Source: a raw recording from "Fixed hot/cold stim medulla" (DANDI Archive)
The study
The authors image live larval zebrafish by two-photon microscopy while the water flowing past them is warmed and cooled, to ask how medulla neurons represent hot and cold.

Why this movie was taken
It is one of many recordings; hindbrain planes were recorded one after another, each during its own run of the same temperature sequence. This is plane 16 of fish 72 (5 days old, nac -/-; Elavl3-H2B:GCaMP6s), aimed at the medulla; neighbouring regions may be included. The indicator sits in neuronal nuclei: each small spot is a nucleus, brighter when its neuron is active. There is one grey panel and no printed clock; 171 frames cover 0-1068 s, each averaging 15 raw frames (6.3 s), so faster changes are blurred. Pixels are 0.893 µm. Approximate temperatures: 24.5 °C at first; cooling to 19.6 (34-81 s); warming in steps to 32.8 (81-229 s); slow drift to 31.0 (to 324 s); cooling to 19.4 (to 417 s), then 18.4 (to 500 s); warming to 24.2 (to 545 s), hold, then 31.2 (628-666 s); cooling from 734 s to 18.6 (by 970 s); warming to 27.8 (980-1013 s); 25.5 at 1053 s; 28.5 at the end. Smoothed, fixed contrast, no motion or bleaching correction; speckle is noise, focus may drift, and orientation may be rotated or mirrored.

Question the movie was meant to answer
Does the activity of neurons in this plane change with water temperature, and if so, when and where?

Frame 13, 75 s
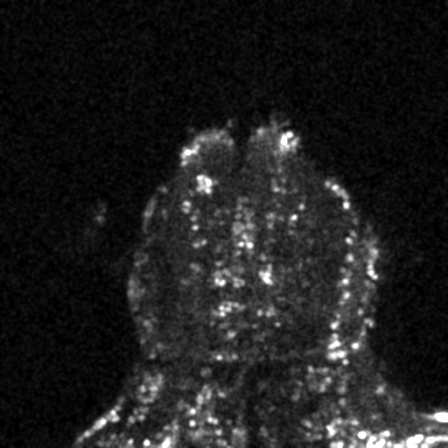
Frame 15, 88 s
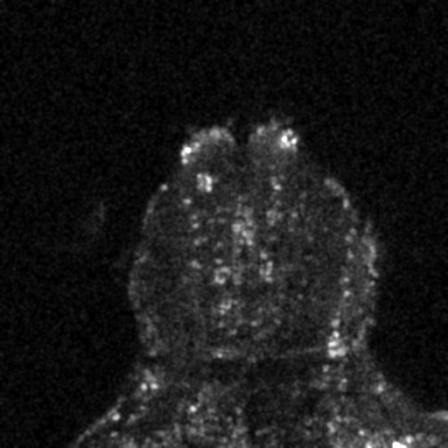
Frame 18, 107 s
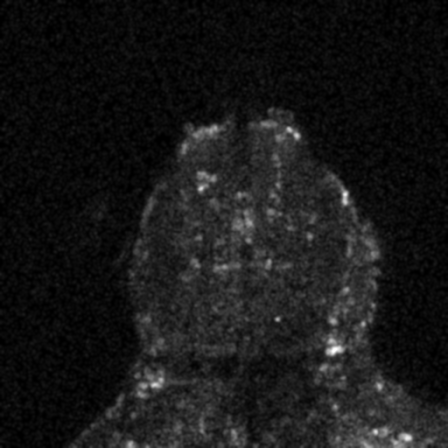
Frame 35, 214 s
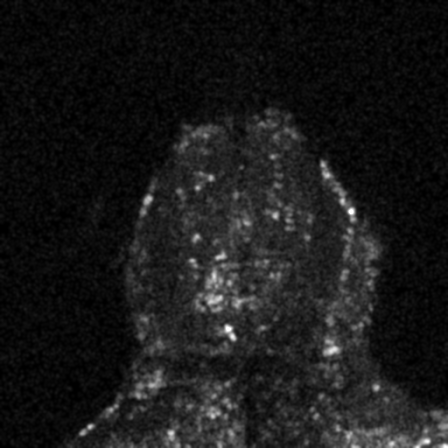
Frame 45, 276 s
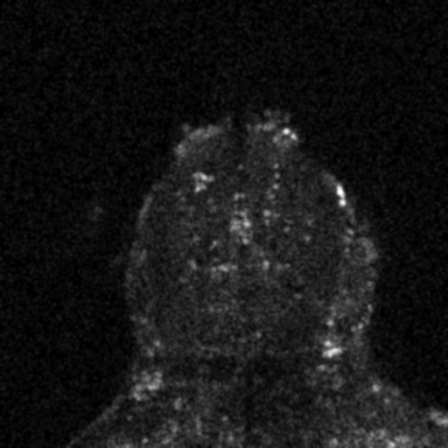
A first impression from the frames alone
One brief, lopsided population burst near peak heat that does not recur. Seen: many dim nuclei brighten together by 214 s while the transverse row stays recognisable, and they are almost dark again by 226-239 s with the water still near its hottest. No comparable burst appears at 666-672 s (about 31 °C) or 1005-1011 s (to about 28 °C). From the notes: a similar burst was seen at 220 s in the neighbouring plane's own run. Inference: these neurons may need a heat threshold above about 31 °C, may habituate, or may fire with an attempted swim or turn, which would suit the left-right imbalance. The time course is near the clearance speed of nuclear GCaMP6s, so the firing was probably shorter than the visible event.

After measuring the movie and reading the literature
One brief, one-sided hindbrain burst near peak heat
As the water neared its hottest, a group of nerve cells in one half of a baby fish's hindbrain lit up for about ten seconds; a neighbouring plane shows a burst leaning to the other side at the same point and a partly similar one in cooler water, which hints at an attempted movement but does not prove it.

No behaviour was recorded, so what caused this burst is untested, and the strictest recurrence test went against my first reading. What is seen is narrower. As the water climbed towards 32-33 C, rostral paramedian hindbrain nuclei lit up for two to three frames: 18 spots reached a mean dF/F of 3.5 at frame 35 and were back to 0.17 by frame 38 with the water still hot. The event leaned to the image left, index 0.74 then 0.89, under every midline tried. Frames at matching focus are dark at those spots, so drift alone does not explain it; a reversible jolt inside a 6.3 s average could still contribute. Averaging may have merged shorter left and right events.

The first reader's 'does not recur' holds for this run on warming ramps: 1 of 7. Some of the same pixels brighten in the cold, with weak pattern similarity and a different focus, so reuse of these cells there is open.

In plane 15 of the same fish the strict detector likewise finds one event, at 219 s on the same ramp, leaning right. A visible later burst at 998 s, in water of about 24-25 C, has a pattern correlation of 0.75 with it, yet only 48% of spots take part and its rise is below the strict threshold because cold activity precedes it. Peak overlap is 40% against 8% by chance, but cold frames reach 32-35%. It is a partial return. It weakens a simple threshold for plane 15 and says little about plane 16's own cells.

An attempted swim or turn remains my lead, at about 50%. Opposite sides on the same ramp suit it, as do smeared frames at some bursts in other runs. Against it, the two hot-ramp events are not smeared, smear tracks bursts poorly overall, and both strict events sit near 32 C. A phasic warming response or a threshold near 32 C therefore stay alive, though most ramps of similar speed gave nothing.

Generality is small: 1 of 5 other movies repeats it, within one fish. The dorsal planes show a different, lateral heat response, and two other fish at other depths show only weak transients.

The record contains no results and I found no paper (a check and searches). The nearest work I opened, PMC4841782, ties one-sided rostral hindbrain activity to turns; PMC10171858 adds steady temperature. What remains new is only the timing on a warming ramp. Tail recording during repeated ramps would decide.

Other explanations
1. Phasic warming response, about 22%. For: both strict events are on the 197-229 s ramp. Against: the other 6 ramps in plane 16 and at least 5 of the other 6 in plane 15 give none, including ramps of similar speed; sides differ.
2. Heat threshold near 32 C, about 15%. For: 2 of 2 strict events near 32 C, none at 31 C in either ventral plane. Against: silence on the rest of the hot plateau, partial return at 24-25 C in plane 15. Not refuted for plane 16's own cells.
3. Brief focus jolt, about 7%. For: plane 15 falls from 3.72 to 0.40 in one frame, fast for a nuclear indicator. Against: drift-matched frames dark; frame 36 pattern r 0.82 with frame 35.
4. Habituation, about 3%. For: the burst comes on the first exposure above 32 C and not later in plane 16. Against: plane 15's partial return at 998 s, and the burst at the same ramp in both planes' separate runs.
5. Spontaneous, unrelated to temperature, about 3%. For: small 603 s echo at steady temperature. Against: alignment of four fish-72 runs, p 0.0008, but that test was post hoc and includes sustained heat cells in planes 5/6.

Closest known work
Nearest opened: PMC4841782 (passages), anterior rhombencephalic turning region: clusters ipsilateral to a turn activate with it, calcium peaks about 2 s later and decays over 5-10 s. Same: one-sided rostral hindbrain event, similar time course. Differs: no temperature; behaviour recorded; our anatomical match is unproven.
PMC10171858 (passages): that region at steady 18-33 C; temperature sets persistence. Differs: no ramps.
PMC6134141 (passages): hindbrain clusters locked to swim bouts, struggles excluded; visual drive.
PMC5025543 (passages): 33 C water as a stressor; behaviour and cortisol only.
PMC5608914, PMC3674334: abstracts only.
Heat-evoked swimming studies by Haesemeyer and colleagues are recalled from memory, not found by search and untested here.
Left as new: only the timing of a one-sided burst on a water-warming ramp, in 2 runs of one fish.

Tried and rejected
Whole-field transient score: mixes bursts with cold responses and drift. Circular-shift synchrony test: post hoc and contaminated. Smear as a motor proxy: absent in the event at issue and confounded by thermal drift. Side of the 998 s burst: depends on midline (-0.02 to 0.40), not used. Full recurrence in plane 15: weakened by the strict detector, now called partial. Same nuclei in cold: focus differs, so unresolved. Firing duration from decay: not resolved at 6.3 s. Anatomical identity: no atlas registration.

